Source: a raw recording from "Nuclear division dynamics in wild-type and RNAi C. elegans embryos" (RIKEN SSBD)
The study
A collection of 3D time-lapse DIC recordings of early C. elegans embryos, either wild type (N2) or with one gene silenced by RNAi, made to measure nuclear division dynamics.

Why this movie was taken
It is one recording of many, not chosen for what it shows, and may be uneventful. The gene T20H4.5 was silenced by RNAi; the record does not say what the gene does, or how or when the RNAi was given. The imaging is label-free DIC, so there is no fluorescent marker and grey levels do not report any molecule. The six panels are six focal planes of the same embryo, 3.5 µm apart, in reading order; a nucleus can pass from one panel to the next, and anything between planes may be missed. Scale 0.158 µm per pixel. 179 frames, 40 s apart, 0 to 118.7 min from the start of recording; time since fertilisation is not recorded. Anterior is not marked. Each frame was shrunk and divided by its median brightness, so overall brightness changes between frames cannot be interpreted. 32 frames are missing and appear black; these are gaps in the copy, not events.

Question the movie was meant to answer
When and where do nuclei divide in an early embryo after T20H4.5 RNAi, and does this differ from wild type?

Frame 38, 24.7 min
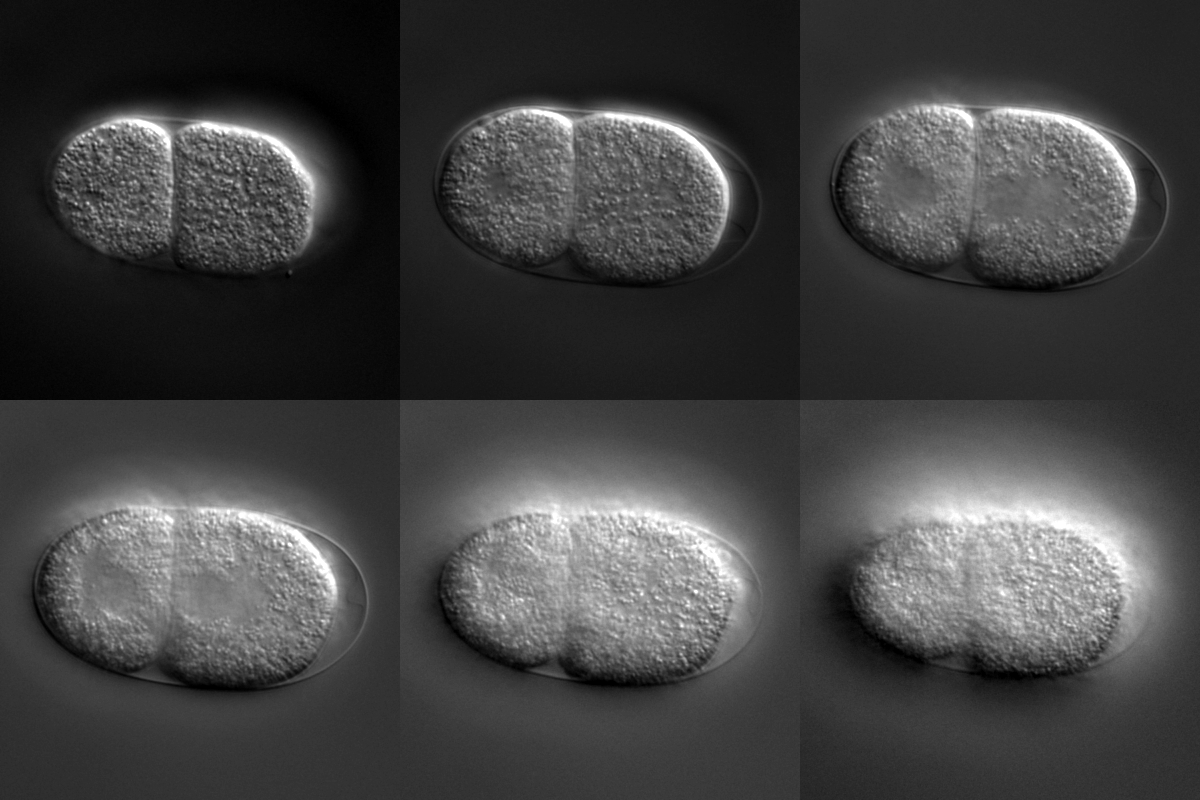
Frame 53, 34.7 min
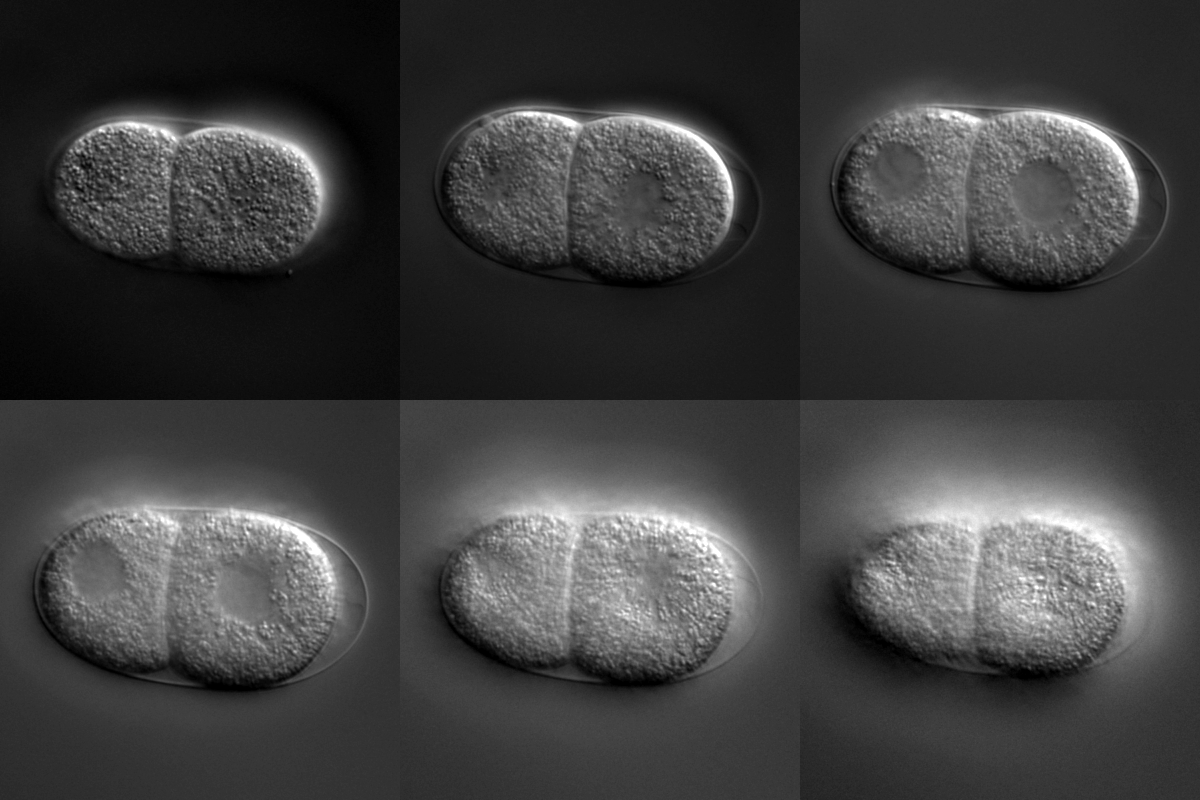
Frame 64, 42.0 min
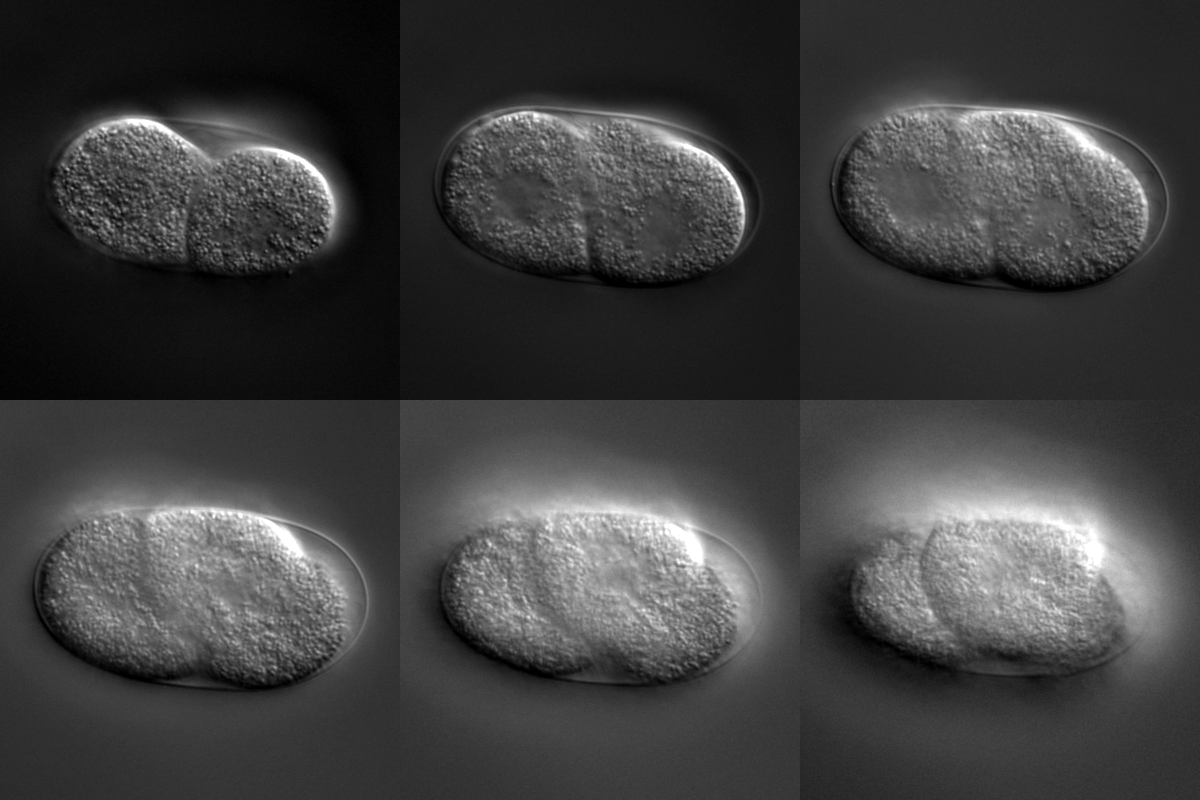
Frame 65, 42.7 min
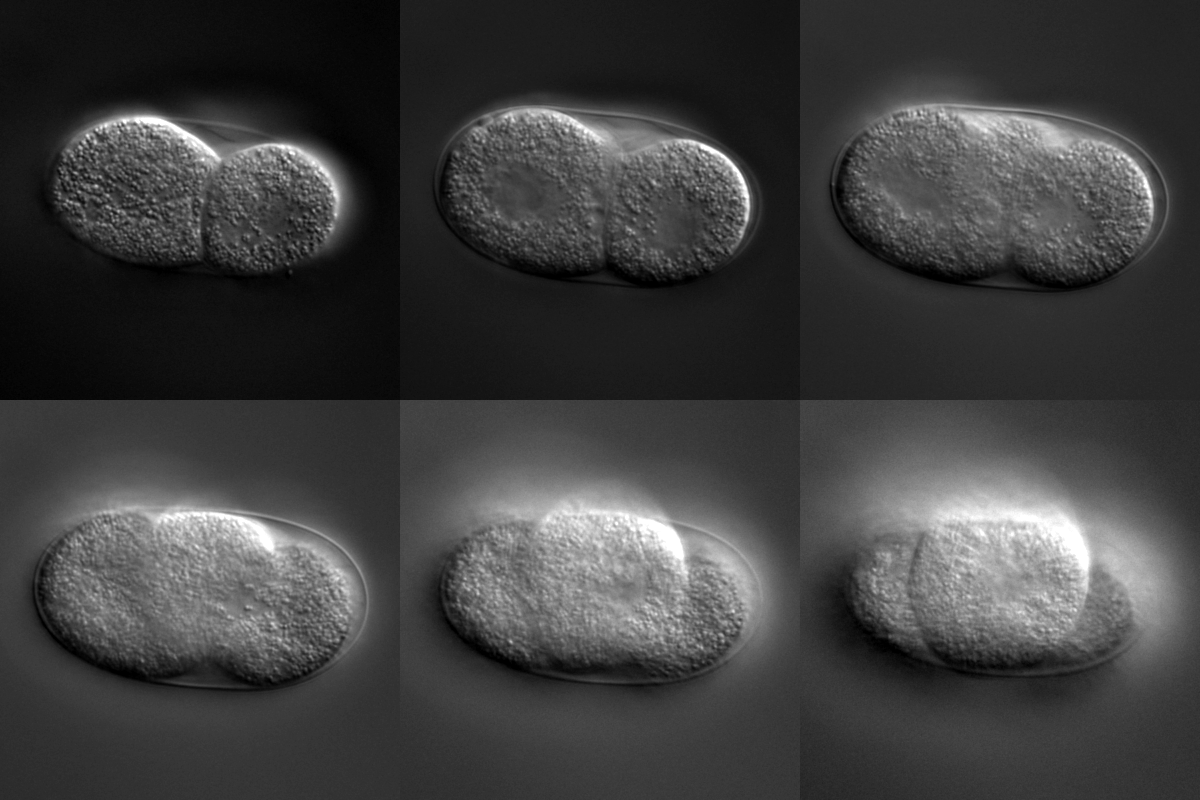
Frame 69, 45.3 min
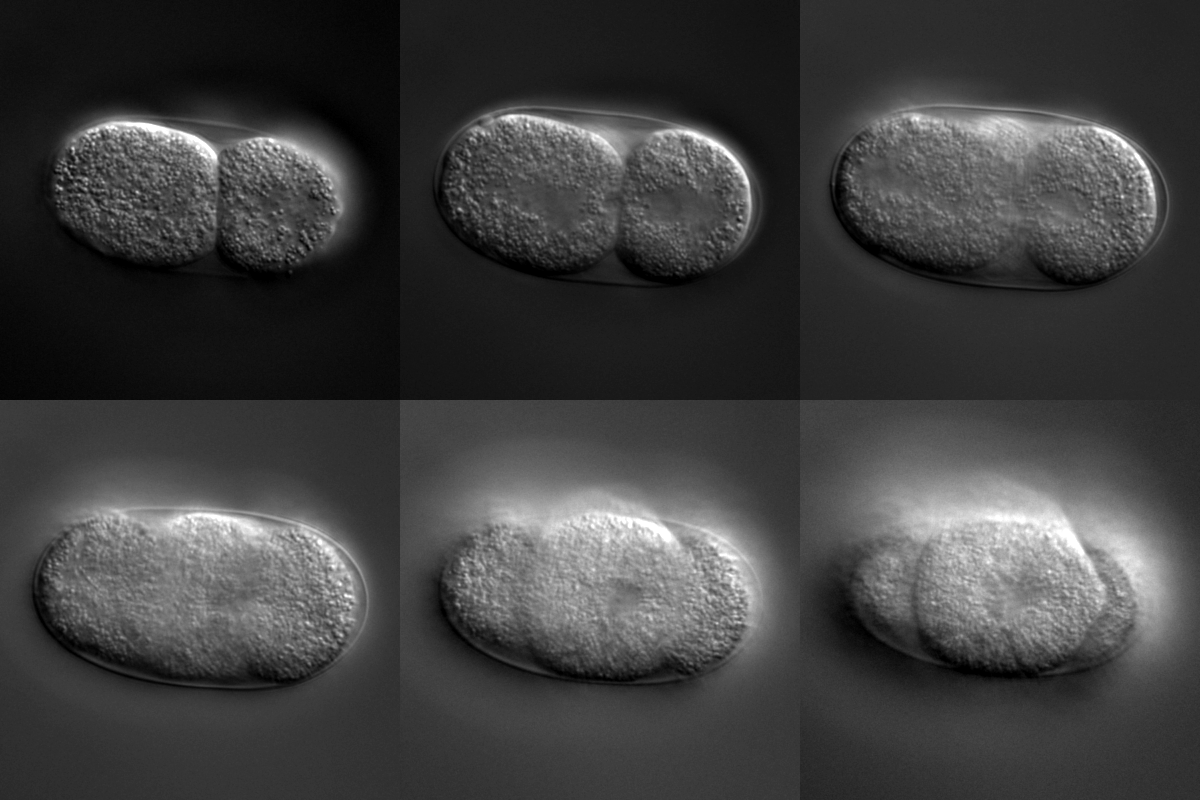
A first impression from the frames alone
Mitosis looks brief while interphase takes up most of the delay. Seen: the nuclear outline blurred at about 12.0 min and the furrow appeared by 17.3 in the zygote; 38.7-39.3 to 42.0 in AB; 65.4-66.7 to 67.4 in ABa; about 73 to 75.4 in EMS; and 110.7-112.0 to 114.0 in the presumed MS. These intervals are about 1-5 min, whereas whole AB-lineage cycles are lengthened by more than 10 min. Inference: most of the lost time lies before envelope breakdown, in nuclear rebuilding, DNA replication or mitotic entry, rather than in spindle assembly or anaphase. If energy is limiting, mitotic machinery seems less sensitive than interphase. A replication-checkpoint or nucleotide-supply delay would look similar. DIC cannot show S phase, and no wild-type envelope-breakdown times were measured here.

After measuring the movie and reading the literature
Slow embryo: no clear sign mitosis is spared
In a worm embryo with a mitochondrial gene silenced, most of the lost time falls before division, but interphase is already most of a normal cycle, and in 3 of the 4 divisions compared with wild type the division itself also took longer, so brief divisions are not evidence that division is spared.

Whether mitosis is spared cannot be settled at this sampling: mitoses last a few 40 s frames, there are two RNAi embryos, no wild type from their session, and no S-phase marker or independent blind scorer.

After T20H4.5 RNAi (a complex I subunit gene) the embryo divides slowly. AB takes 23.3 min furrow to furrow, P1 28.3, ABa 25.3; three wild types take 12.6-13.7, 15.3-16.4 and 14.0-15.0. The first reader noted brief mitoses, placed most of the delay before envelope breakdown, and suggested that mitosis is less sensitive. It measured no wild type, and named the refuting result: proportionally shorter wild-type mitoses.

I scored outline loss and first shape change in six movies from labelled strips and 99 label-hidden crops, keeping gaps as brackets.

Two parts of the reading hold. Mitosis lasts about 2-6 min, and 80-100% of the extra minutes lie before breakdown in 3 of 3 cells here and 3 of 3 in the second RNAi embryo. That is expected of any uniform slowing, since interphase is about 85% of the wild-type AB cycle.

The inference of lower sensitivity does not follow. Mitosis ranges lie above wild type in 3 of 4 cells (P0 1.8x, AB 1.7x, P1 2.3x; ABa 1.2x is unresolved). Pooled, mitosis is stretched 1.8x [1.5-2.2] and interphase 1.8x [1.7-1.9].

Evidence the other way is real. The second RNAi embryo gives 1.3x [1.0-1.6] against 1.6x [1.5-1.7], with a longer mitosis resolved in 1 of 4 cells. Mitosis has the lower point ratio in 4 of 6 cells over both embryos. One hidden-label score (main frame 60) would cut AB mitosis to about 1.7 min and the three-cell ratio to about 1.5x. Missing frames touch the P0 and P1 furrows, the cells with the strongest stretch. Ranges cover frame uncertainty only.

The simplest reading of the main embryo is uniform slowing (about 55%); a modest interphase bias remains possible (about 30%). Low energy, or a cooler session, could slow all phases; neither was tested. Replication delay alone would not lengthen P0 and P1 mitosis.

The record reports no results and no source paper could be read. Mitochondrial or oxygen perturbation is known to touch mitosis (spd-3; anoxia). No phase timing for this gene was found in a limited search. The finding is an ordinary correction: minutes lost are not the same as sensitivity.

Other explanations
1. Interphase selectively delayed, mitosis relatively spared (first reader). For: second RNAi embryo 1.3x vs 1.6x (P 0.93 from brackets only), main ABa 1.2x, frame-60 alternative. Against: main P0 1.8x and P1 2.3x, second embryo ABa 2.0x. About 30%.
2. Mitosis more affected than interphase. For: main P1 (2.3 vs 1.7) and second embryo ABa (2.0 vs 1.5), 2 of 6 cells. Against: the other 4. About 10%.
3. Pure replication-checkpoint or nucleotide delay. Hydroxyurea lengthens pronuclear meeting to NEBD; alone it does not predict longer P0 and P1 mitoses. May contribute. About 5%.
4. Temperature or session difference, a rival for cause and not exclusive of the above. RNAi movies share date code 040902, no wild type does; cooling would slow all phases. Cannot be tested here. About 20% as a contributor.
5. Sampling artefact. Gaps could inflate main P0 (18.0-18.7 missing) and main P1 (46.0-46.7 missing); starting the P0 furrow at the 17.3 notch still gives about 5 min. Plane spacing and shrinking could blur outlines, but the same processing applies to all six movies. It could hide or create a difference in a single cell; it cannot create the 10 min cycle delay.

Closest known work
Nearest: PMC4463008 (opened, passages): T20H4.5 RNAi as a complex I subunit gene gives embryonic lethality, reduced by yeast Ndi1p. Same gene; no cell-cycle timing in the passages read. Left as new: only the split of slowing between interphase and mitosis in two embryos.
PMC10488725 (opened, passages): spd-3, mutant in a mitochondria-localised protein; NEBD to anaphase 180 to 273 s in the zygote, pronuclear meeting to NEBD unchanged. Same direction for mitosis; that paper argues its chromosome-position phenotype is not due to ATP alone.
PMC5058509 (opened, passages): hydroxyurea delays pronuclear meeting to NEBD; different perturbation.
PMC1343549 (opened, passages): anoxia arrests blastomeres in interphase, prophase and metaphase; arrest rather than slowing.
PMC2265476 (opened, passages): RNAi phenotype signatures include a mitochondrial class; no T20H4.5 timing found.

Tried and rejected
A texture minimum/area curve was too noisy to date NEBD to a frame, since asters are smooth too; used as background only. Judging from minutes lost instead of ratios was rejected, because interphase would hold most of any uniform delay. EMS and MS were not compared. A rerun of the propagation with the frame-60 alternative was not done; its effect is given by arithmetic.

